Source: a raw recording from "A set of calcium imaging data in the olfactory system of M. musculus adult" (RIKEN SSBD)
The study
In vivo two-photon GCaMP imaging of the adult mouse olfactory system (sensory neuron cell bodies, their axon terminals in glomeruli, mitral/tufted cells), comparing activity during nasal airflow and during odors at several dilutions.

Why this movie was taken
It is one trial of a concentration series with butyric acid and 'Hex' (hexanoic acid or hexanal) in a living, tracheotomized mouse. GCaMP3 reports calcium in mitral/tufted cells of the olfactory bulb (dendrites in glomeruli, inferred). Odor here: butyric acid 1:900 (inferred from the file label). Artificial sniffing, one cycle per 0.6 s (inferred). Stimulus times are not recorded; onset near 55 s is inferred from sampled trials of the series, and offset is unknown. Both panels show the same 497 x 24 µm strip, 0.66 µm per pixel. Top: fluorescence in gray, lightly smoothed. Bottom: dF/F against the mean of 48-53 s, 4 µm blur: black no change, red +30%, yellow +80%, white +150% or more, blue -25%, cyan -50%. 208 frames, 0.106 s apart, each the mean of 3 scans, cover 48.0-69.8 s of a 73 s recording. No motion or bleaching correction, so tissue movement can also change dF/F; detector offset is not subtracted.

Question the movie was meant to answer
Does mitral/tufted cell calcium change around the odor at this dilution, and if so where, when and in which direction?

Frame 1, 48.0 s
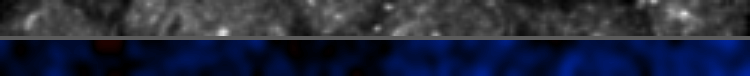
Mitral and tufted cells, the bulb's output neurons, send apical dendrites into glomeruli. There the axons of sensory neurons that share one odorant receptor release glutamate onto them, while periglomerular and other local interneurons inhibit both the axon terminals and the dendrites. GCaMP3 in the mitral/tufted cells reports calcium that enters during depolarization and spiking. The strip crosses several rounded patches of labelled neuropil, probably dendritic tufts within glomeruli, separated by dimmer gaps. The small bright spots may be thicker dendrites or cell bodies cut in cross-section.

Because the mouse is tracheotomized, artificial sniffing sets the nasal airflow independently of its breathing. In other work, airflow alone can drive olfactory sensory neurons mechanically, so these cells may already follow a 0.6 s rhythm. The trial asks whether butyric acid adds excitation to that background, or suppresses it through inhibition, and in which glomeruli.

The network is now at its pre-odor baseline, about 7 s before the inferred onset. Calcium signal sits slightly below the reference mean over much of the strip, most clearly toward one end, and no glomerulus is strongly active. This shallow, broad dip could be the low phase of an airflow-locked rhythm, but one frame cannot separate that from tissue movement.

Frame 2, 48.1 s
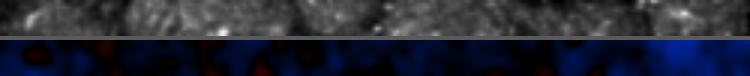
The mitral/tufted cells remain at their pre-odor baseline, with no glomerulus clearly activated or suppressed. Over this 0.1 s, about a sixth of an artificial sniff, the shallow dip eases toward the reference mean across much of the strip. It persists, and deepens slightly, in the dendritic tufts of the patch near one end that holds a bright spot. These shifts are small, and the scattered weak rises elsewhere do not fill any glomerulus, so flicker between frames could account for them.

If the uneven recovery is real, glomeruli may be following the airflow with different phases, since each receives axons carrying its own receptor and has its own local inhibition. A slight shift of the tissue in depth is an equally good explanation. GCaMP3 usually takes several hundred milliseconds to decay, so it would blur a 0.6 s rhythm, and only a dip that returns over several cycles would support airflow locking.

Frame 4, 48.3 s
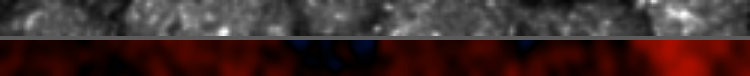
The mitral/tufted cells of the end glomerulus, the patch with the bright spot, appear to receive a burst of excitation with no odor present. In about 0.2 s their dendritic tuft swings from about 9% below the reference mean to about 15% above it, and to nearly 20% on the side facing the neighbouring glomerulus. It crosses the mean within the first 0.1 s and then climbs further. The rise fills the patch and drops off near its border, as expected if sensory axons sharing one receptor drive the whole tuft together. Most other patches rise only weakly, and one mid-strip patch stays near the mean, so the cells do not share the change equally.

The likeliest cause is airflow-driven input during one artificial sniff, perhaps amplified by dendritic glutamate release within the glomerulus. The earlier dip here now looks more like the trough before this rise than flicker. Structures hold their lateral positions, but a depth shift remains possible, and one upswing does not establish a rhythm.

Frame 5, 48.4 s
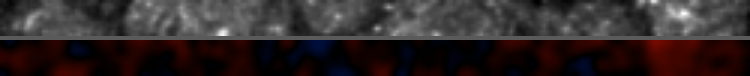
The mitral/tufted cells of the end glomerulus are already losing the calcium they gained, so the excitation looks like a brief pulse. Within 0.1 s their tuft falls from about 15% above the reference mean to about 6%. It still stands out as the most elevated patch, and calcium remains highest, about 9% up, on the side facing the neighbouring glomerulus. The other patches drift back to a mottled signal around the mean, with weak dips no larger than flicker.

Sensory input has probably waned as the sniff's airflow phase passed, perhaps helped by periglomerular inhibition, leaving pumps and exchangers to clear calcium. The fall is quick for GCaMP3, but the reference mean includes active phases, so true rest lies lower and the fractional decay is less steep than it seems. A depth shift could also contribute, since the weak rise elsewhere faded at the same time. A return to the trough and another rise about 0.6 s after the first would favour airflow.

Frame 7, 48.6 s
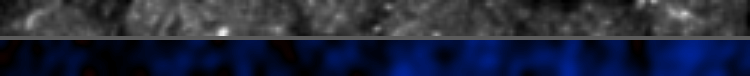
The mitral/tufted cells of the end glomerulus have returned to a low-calcium phase, completing one rise and fall without odor. Their tuft drops from about 6% above the reference mean, through the mean at 48.5 s, to about 9% below it. This trough comes about 0.5 to 0.6 s after the earlier one, close to the artificial sniff period, so airflow locking gains support, though one cycle cannot establish it.

Cells in the large mid-strip patch and the patch beside the end glomerulus dip too, and were already 4-5% below the mean at 48.5 s, when the end tuft was only reaching it. The end tuft may simply have had further to fall, or its input may arrive slightly later in the sniff. Sensory drive has probably waned between airflow pulses. The dip need not mean active inhibition, because the reference averages high and low phases. Its breadth and speed for GCaMP3 also fit a rhythmic depth shift, which airflow itself could cause.

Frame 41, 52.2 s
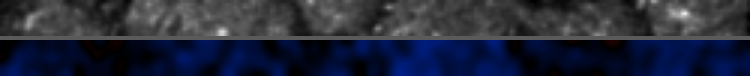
The mitral/tufted cells remain in their pre-odor state, with the same low-calcium phase as at 48.6 s and no sustained activation or suppression. Their rhythm persists: between 48.6 and 52.2 s the end glomerulus pulses once every 0.60 s, with peaks ranging from about 4 to 21% above the reference mean. The latest pulse, from about 8% below at 51.7 s to 21% above at 51.9 s and back below by 52.2 s, is among the largest. A pulse on every one of six sniffs strongly favours airflow locking.

The large mid-strip patch and the one beside the end glomerulus rise too, by about 9-12% in this sniff, while the wedge-shaped patch between glomeruli and those toward the other end follow weakly and variably. The large mid-strip cells drop below the mean by 52.1 s, when the end tuft is only reaching it, repeating the order seen earlier. Probably receptor-specific sensory axons respond unequally to airflow, and the end glomerulus receives stronger drive. The step in amplitude near its border favours calcium over uniform movement, but an airflow-linked depth shift still cannot be excluded. Any odor response must stand out against this cycle.

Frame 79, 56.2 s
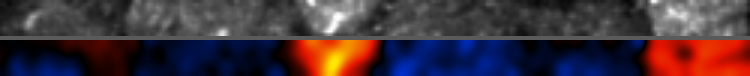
Butyric acid has probably reached the nose, and the mitral/tufted cells of two glomeruli are now strongly excited. The end glomerulus responds first: its tuft jumps from about 8 to 38% above the reference mean at 55.3 s, and the wedge-shaped glomerulus near mid-strip follows about 0.1 s later. A thick process in the wedge, probably a dendrite, rises most, to about 85% at 56.1 s.

Their time courses differ. The wedge follows the sniff, dipping to about 20% at 55.8 s and peaking near 60% at 56.1 s. The end tuft holds about 50-55% until 55.8 s, then declines steadily to about 30% without a second pulse, so its drive is failing within one sniff of onset. Sensory adaptation, depolarization block or rising inhibition could do this. Opposite changes with sharp glomerular borders make depth movement an unlikely main cause.

Most other glomeruli lose nearly all of their airflow pulses from 55.2 s on. The large one beyond the wedge sits about 8-13% below the mean, at or beneath its earlier troughs. The wedge still pulses, so airflow has not stopped; because the loss coincides with odor arrival, lateral inhibition is the likeliest cause, and gradual bleaching would not act so abruptly.

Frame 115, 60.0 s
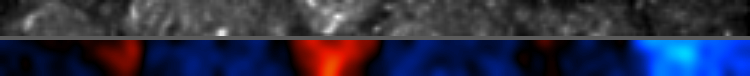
The end glomerulus has reversed: its mitral/tufted cells, strongly excited at 56.2 s, are now suppressed below their pre-odor state. Their calcium fell through the reference mean at about 56.7 s, was about 25% below it by 57.9 s, and now averages 31% below, about 45% at the former bright spot. This lies far beneath the earlier pre-odor troughs, and the sniff pulse is gone. Much of its baseline calcium therefore probably came from airflow-driven activity that has now been silenced.

The wedge still follows every sniff, most recently from about 25% up to nearly 60% above the mean at 59.7 s and back. Pulses elsewhere are regrowing while the wedge stays driven: the patch beside the end glomerulus reaches about 10% from 58.5 s, matching its best pre-odor pulses, and the large flanking patches recover more slowly. Airflow therefore persists, and the loss is specific to the end glomerulus. Its sharp border and steady neighbours argue against tissue movement. Candidates are inhibition that grows with excitation, as proposed for other mitral/tufted glomeruli (PMC11908152), receptor adaptation, or depolarization block of the sensory neurons.

A narrow zone at the outer border of one flanking glomerulus has risen since about 57.5 s to about 15%, a slower kind of response. Whether odor is still present is unknown.

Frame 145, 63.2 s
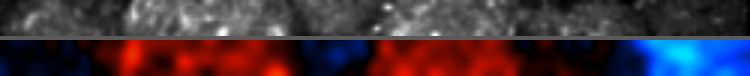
The bulb's activity pattern has flipped: the mitral/tufted cells of the wedge have lost their odor excitation, while the large glomeruli on either side of it now respond strongly to each sniff. The wedge gave a last full pulse of about 60% at 60.9 s and a smaller one at 61.5 s, then returned to the mean by 62.2 s. Its tuft now sits about 2-6% below it. The two flanking tufts swing from near the mean at 63.0 s to about 20% above it at 62.6 s, and are high again by 63.2 s. Before the odor their peaks stayed below about 10%.

The odor has probably ended during 61-62 s. The flanking pulses were already growing before that, reaching 5-8% while the wedge was still fully driven at 60.9 s and 13-14% as it weakened, then jumping to 20-29% at 62.1 s. Release from lateral inhibition at odor end can explain the jump, but the earlier growth also needs waning inhibition or a slowly building excitation of their own.

The end glomerulus stays silent, averaging 34% below the mean, while the patch beside it still pulses, up to 18% at 61.4 s and less by 63.2 s. Its suppression therefore outlasts the wedge's excitation, favouring slow recovery of its sensory neurons over brief inhibition, though prolonged local inhibition remains possible.

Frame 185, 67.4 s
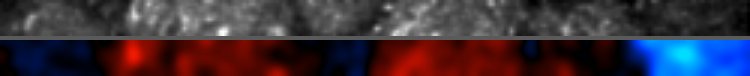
The bulb's post-odor pattern persists but is fading: the mitral/tufted cells of the end glomerulus remain silenced, and the two flanking glomeruli still follow the sniff with shrinking peaks. The end tuft averages about 34% below the reference mean, close to 50% at its former bright spot, with no pulse or recovery. Lasting depolarization block or adaptation of its sensory neurons, or prolonged inhibition, could explain this, but GCaMP3 may miss small pulses at such low calcium.

The flanking tufts swing from near the mean at 67.2 s to about 16-19% above it at 66.9 s, down from about 25% near 64 s; the one farther from the end glomerulus has weakened more. This slow decline makes a brief rebound after lateral inhibition less likely; waning disinhibition or residual odor could sustain it. The wedge regained weak pulses, up to about 10% at 65.1 s, and is again within a few percent of the mean. The patch beside the end glomerulus keeps pulsing at or below its pre-odor size, so any disinhibition does not simply spread to the nearest neighbour.

The narrow zone at one flanking glomerulus's outer border has eased from about 35% at 63.9 s but stays elevated even in the trough. Its structures keep their lateral position, so a slowly decaying calcium signal is more likely than local displacement, though a depth shift is not excluded.

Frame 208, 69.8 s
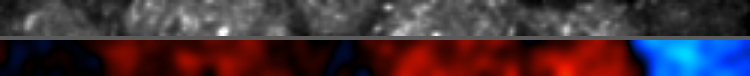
The patch beside the silenced end glomerulus has strengthened: in the last two sniffs its mitral/tufted cells rise to about 15% and then 19% above the reference mean, as much as the larger of the two flanking responses. In the preceding sniffs it reached only about 4-8%. All three glomeruli fall to near the mean at 69.6 s and rebound by 69.8 s. The patch is slightly ahead at 69.7 s, but at 69.3 s it peaked together with the flanking tufts, so an earlier sensory input is not established. Slow release from lateral inhibition or recovering sensory input could explain the gain, but two pulses may only be a fluctuation, since this patch has reached similar size before.

The flanking tufts dipped to weaker pulses around 68 s and partly recovered, to 14-19% at 69.3 s. The narrow border zone, long elevated, fell to the mean by 68.4 s and now only pulses. The wedge follows weakly, within about 5% of the mean.

The end tuft still averages about 34% below, without a pulse. It has been deeply suppressed for about 12 s, since 57.9 s, which favours sensory neurons blocked or adapted after strong excitation, though prolonged inhibition is not excluded. Around this odor, then, calcium changed in both directions, glomerulus by glomerulus.

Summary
Sensory axons sharing one odorant receptor excite the mitral/tufted cells of each glomerulus, while local interneurons restrain them. Before odor (48.0-55 s), most glomeruli pulsed once per 0.60 s sniff, the end glomerulus most strongly, with peaks about 4-21% above the mean. This suggests that airflow alone drives its cells.

At 55.3 s the end glomerulus switched on, and the wedge about 0.1 s later, while other glomeruli lost most of their airflow pulses. The wedge pulsed with every sniff at about 60% until 60.9 s, weakened at 61.5 s and returned to baseline by 62.2 s. Such abrupt edges probably mark odor arrival and removal, and make adaptation an unlikely cause of the wedge's loss. The end glomerulus peaked near 55% at 55.7 s, crossed the mean at about 56.7 s, and then stayed 25-35% below it, without pulses, to 69.8 s. Pulses elsewhere regrew during the odor, and in the two flanking glomeruli overshot to 20-29% at its end, then slowly faded.

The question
Yes: mitral/tufted calcium changes in both directions, glomerulus by glomerulus. The wedge is excited (55.4-62 s, about 60% on average and 85% in its thick process). The end glomerulus is excited for about 1.4 s, then suppressed. Flanking glomeruli are dampened from 55.2 s and enhanced after about 61 s.

The response is tied to this odor. In other trials of the series, butyric acid at 1:300, 1:2700 and 1:8100 gave nearly the same wedge and end-glomerulus time courses, and the end glomerulus pulsed again before each odor. With 'Hex' 1:900 it kept pulsing, and the wedge was not excited. Sharp borders, lateral positions held within about 0.4 µm and this repetition make movement or bleaching an unlikely cause. Stimulus times are still not recorded, no odorless trial was available for comparison, and uncorrected detector offset makes the percentages approximate.

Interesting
1. The end glomerulus's silence outlasts the wedge's excitation by at least 8 s, and hardly depends on dilution over a 27-fold range, so its receptors may be saturated even at 1:8100. Mouse sensory neurons can burst and fall silent under cAMP overload, although mainly when olfactory marker protein is missing (PMC7198493). Adaptation, or inhibition that grows with excitation (PMC11908152), is the alternative. The silence is clear, its cause uncertain. Image calcium in its sensory axon terminals, block GABA receptors locally, and dilute further.

2. Flanking glomeruli follow the sniff more strongly after odor. Their pulses were already growing before the wedge's drive ended, so release from its inhibition is not the whole story. For the flanking glomerulus farther from the silenced one, the mean rise at 62-64 s was about 24, 14, 8 and 5% from 1:300 to 1:8100, as slowly clearing odor might give; the other showed no clear trend. Single trials per dilution, possibly run in that order, limit this. Repeat in random order with an odor sensor at the nose and silenced periglomerular cells.

3. The wedge keeps its peak size over about nine cycles while the end glomerulus fails within two sniffs. Before odor, glomeruli also peaked at slightly different times: the end glomerulus about 0.02 s after the large flanking one nearer to it, and the patch at the opposite end about 0.1 s after, with the same order in sister trials. Receptor identity could set both timing and endurance. I am confident of the contrast, less of the phases at this frame rate. Test with faster imaging and recorded airflow.

